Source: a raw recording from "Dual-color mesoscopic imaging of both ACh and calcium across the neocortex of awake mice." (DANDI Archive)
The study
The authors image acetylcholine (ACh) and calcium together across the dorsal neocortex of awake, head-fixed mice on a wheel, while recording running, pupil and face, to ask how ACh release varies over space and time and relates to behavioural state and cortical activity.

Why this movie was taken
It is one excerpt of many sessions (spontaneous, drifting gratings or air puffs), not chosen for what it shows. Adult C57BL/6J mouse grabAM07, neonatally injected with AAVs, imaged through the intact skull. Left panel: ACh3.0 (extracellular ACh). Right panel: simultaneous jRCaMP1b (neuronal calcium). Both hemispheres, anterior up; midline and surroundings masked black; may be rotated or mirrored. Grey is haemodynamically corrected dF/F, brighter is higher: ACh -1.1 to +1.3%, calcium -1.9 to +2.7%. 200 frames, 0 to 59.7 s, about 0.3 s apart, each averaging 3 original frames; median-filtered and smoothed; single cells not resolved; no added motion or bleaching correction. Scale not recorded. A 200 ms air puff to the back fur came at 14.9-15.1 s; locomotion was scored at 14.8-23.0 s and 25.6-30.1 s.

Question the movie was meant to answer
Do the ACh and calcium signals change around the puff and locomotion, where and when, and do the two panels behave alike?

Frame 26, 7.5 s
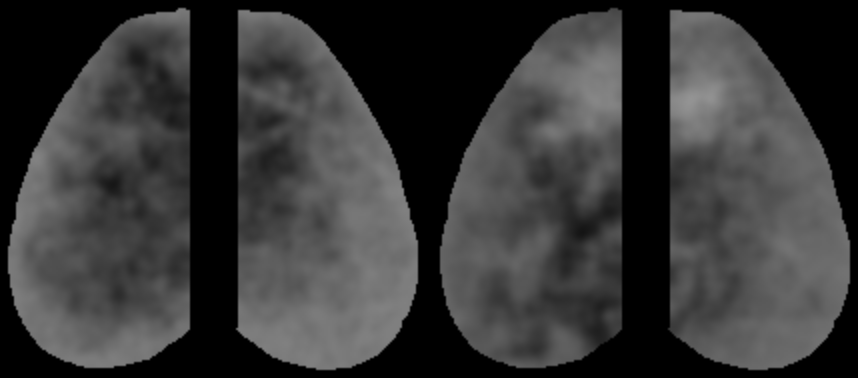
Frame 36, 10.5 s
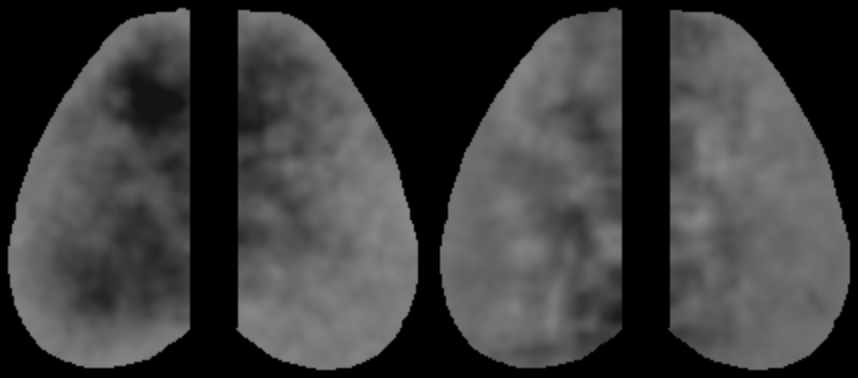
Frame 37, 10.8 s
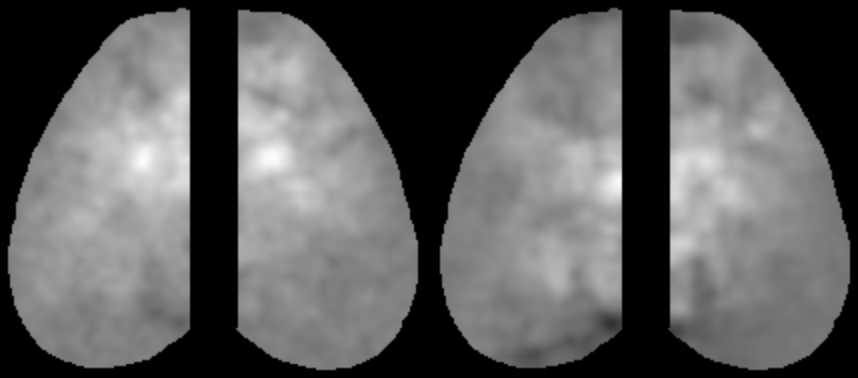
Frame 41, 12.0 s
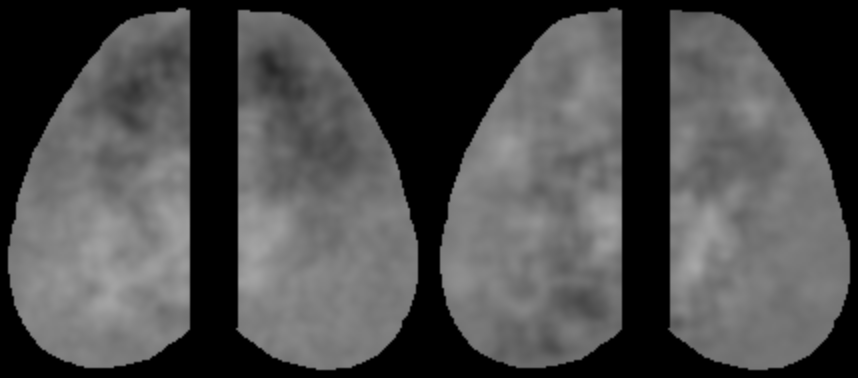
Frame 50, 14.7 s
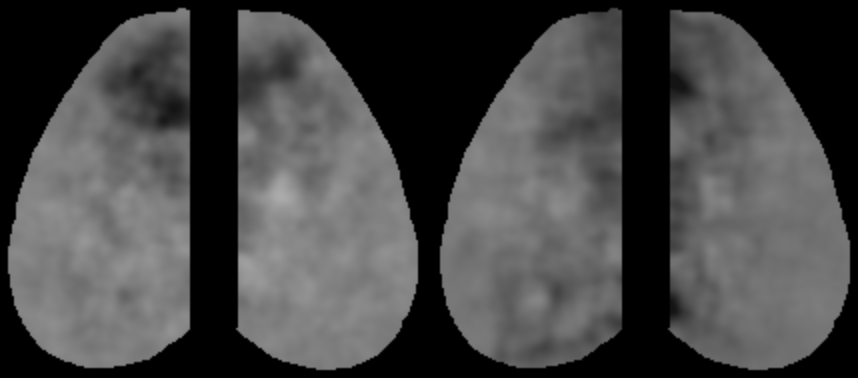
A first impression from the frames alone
Resting ACh pulses have different maps. Seen: the pulse at 6.6 s fills medial-central and posterior cortex but spares part of the frontal trough. At 10.8 s two small mirror-image foci appear farther back than the frontal trough. At 36.9 s the pulse is mainly anteromedial. At 49.2 s it covers medial motor cortex plus a large posterior area of one hemisphere. At 55.2 s (earlier note) it is medial-central and posterior. None coincides with scored running. Inference: separate groups of basal forebrain neurons may be recruited in different combinations, possibly by different small movements, so ACh release is not one global arousal signal scaled up and down.

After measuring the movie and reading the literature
Resting acetylcholine pulses vary from front to back
In one recording of a mouse, five brief acetylcholine pulses outside scored running shared one main pattern across the cortex, but the balance between front and back differed from pulse to pulse, so they were not one map made brighter or dimmer; a second mouse gave weaker support and three other movies did not show it clearly.

First, what could not be tested. The control (395 nm) channel, face video and frame-by-frame wheel speed are not in the movies, so neither an imperfect haemodynamic correction nor a link to small movements can be settled. Only five pulses are available, too few to cluster. Three of four other testable movies do not show the effect clearly, including a second session of the same mouse.

Acetylcholine in the cortex rises in brief pulses even outside scored running. The question is whether every pulse is the same map, brighter or dimmer. Five pulses are present here. After subtracting the second or so before each, they look more alike than on the grey display: all are bilateral and medial, and one shared map carries about 93% of their power. The posterior patch in one hemisphere at 49.2 s is a fixed left-right asymmetry. The mirror-image foci at 10.8 s stand out largely because frontal cortex started darker, partly below the display floor.

What remains is variation along one axis. At 36.9 s frontal cortex rose by 1.3% and left posterior cortex by 0.2%; at 55.2 s the figures were 0.4% and 0.9%. Scaling one map cannot produce that crossing. Surrogates built from quiet frames reject it whichever single pulse is left out (5 of 5), for four ways of measuring the change and after discarding clipped pixels. The axis is symmetric between hemispheres. One pulse, 36.9 s, is by far the most frontal.

One other mouse, AM06, also shows pulses that spare or favour frontal cortex and rejects a single map (p=0.001), but not with 1.2 s averages or without its first pulse. So the finding is firm as a measurement in one recording and weak as a general statement.

Several results count against a simple story. The frontal pulse came in a 3 s bin with slight wheel movement, but a later bin with more movement had no such pulse. The frontal map resembles running, but so does the 11.1 s pulse. The frontal pulse has a similar calcium map, as a shared correction artefact might give; three other pulses have little calcium change. Ongoing activity between pulses contains a similar axis, so an overlapping frontal fluctuation is the strongest rival.

The reader's conclusion, that this is not one scaled signal, holds in this movie. The mechanism, separate basal forebrain groups, is untested. The idea is close to print: the source describes spatially heterogeneous ACh, another paper reads it as different anterior and posterior sources, and axon imaging finds a common signal plus heterogeneity. The decisive test is many pulses per session, with face movement and the 395 nm channel.

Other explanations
1. One global signal scaled by amplitude. Fits 93% of map power, and suffices in 3 of 4 other testable movies. Against in the main movie: rank-1 tests and crossed amplitudes. 3% for the main movie.
2. Global pulse plus an independent ongoing frontal fluctuation that overlaps it. For: resting activity between pulses contains a component resembling the axis (|r|=0.65, 10% of variance), and frontal cortex has its own slow high state at 15-32 s. Against: the null is drawn from that same activity; the 36.9 s frontal-minus-posterior jump is 11 quiet-frame sd. 22%; it may be the same biology.
3. Residual haemodynamic, motion or shared 395 nm correction signal. For: the 11.1 and 36.9 s pulses have raised calcium with a similar map (r=0.82, 0.79), and 36.9 s is the pulse that defines the axis; the 49.2 s calcium map is also similar (r=0.75) though small. Against: at 6.6, 49.2 and 55.2 s mean calcium change is within 1 sd; fast onset; smooth same-sign maps. Not excluded. 18%.
4. Timing: 0.3 s frames catching different phases of one spreading pulse. For: frame 164 is more posterior and 165 adds frontal; AM06 loses significance with 1.2 s averages. Against: the main movie keeps it with 1.2 s averages. 7%.
5. Fixed sensor expression or display clipping. Explains the left-right asymmetry and some frontal understatement, but rejection survives removing clipped pixels.

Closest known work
Nearest opened: PMC10238096 (passages), imaging of cholinergic axons across dorsal cortex: a broad common behavioural-state signal plus a subset of axons with heterogeneous activity, and responses that differ between similar whisking bouts. Same: shared signal plus heterogeneity. Differs: axon calcium, not extracellular ACh maps; it warns that limits of fluorescence can look like decorrelation. Left as new: a pulse-by-pulse front-back axis in ACh maps, clear in one recording.
Lohani et al. 2022 (source; not opened, known via): state-dependent, spatially heterogeneous ACh in the same data; may already contain this.
PMC8654357 (passages): rostral and caudal cholinergic neurons share much but differ in coupling to pupil and orofacial movement. Differs: fibre recordings, no cortical maps.
PMC13251989 (passages): ACh photometry; facial twitches and whisking evoke brief ACh, smaller in auditory than prefrontal cortex for twitches, absent in GFP and 405 nm controls. Differs: averages at three sites.
PMC11281783 (passages): projection specificity likely underlies ACh heterogeneity across dorsal cortex.

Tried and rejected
Five distinct maps or clusters: not supported; five pulses are too few for clustering. One-hemisphere posterior patch: fixed asymmetry. Separate foci at 10.8 s: mostly darker, partly clipped frontal baseline. My first reading that the frontal pulse marks a small wheel movement and that the frontal end is specifically the running map: withdrawn. First pass across movies looked stronger (4 of 5 rejected scaling) but included overlapping AM08 pulses and an AM06 pulse about 1 s before running; isolated pulses left the main movie and AM06. My first clipping check used a floor that was too low and found none; repeated with the true floor. Processing: 3-frame averaging blurs timing, and smoothing and a fixed grey range can reshape foci and clip, but none of these by itself changes the front-back balance by pulse; the haemodynamic correction could, and cannot be checked. The 60 s excerpt limits the number of pulses.

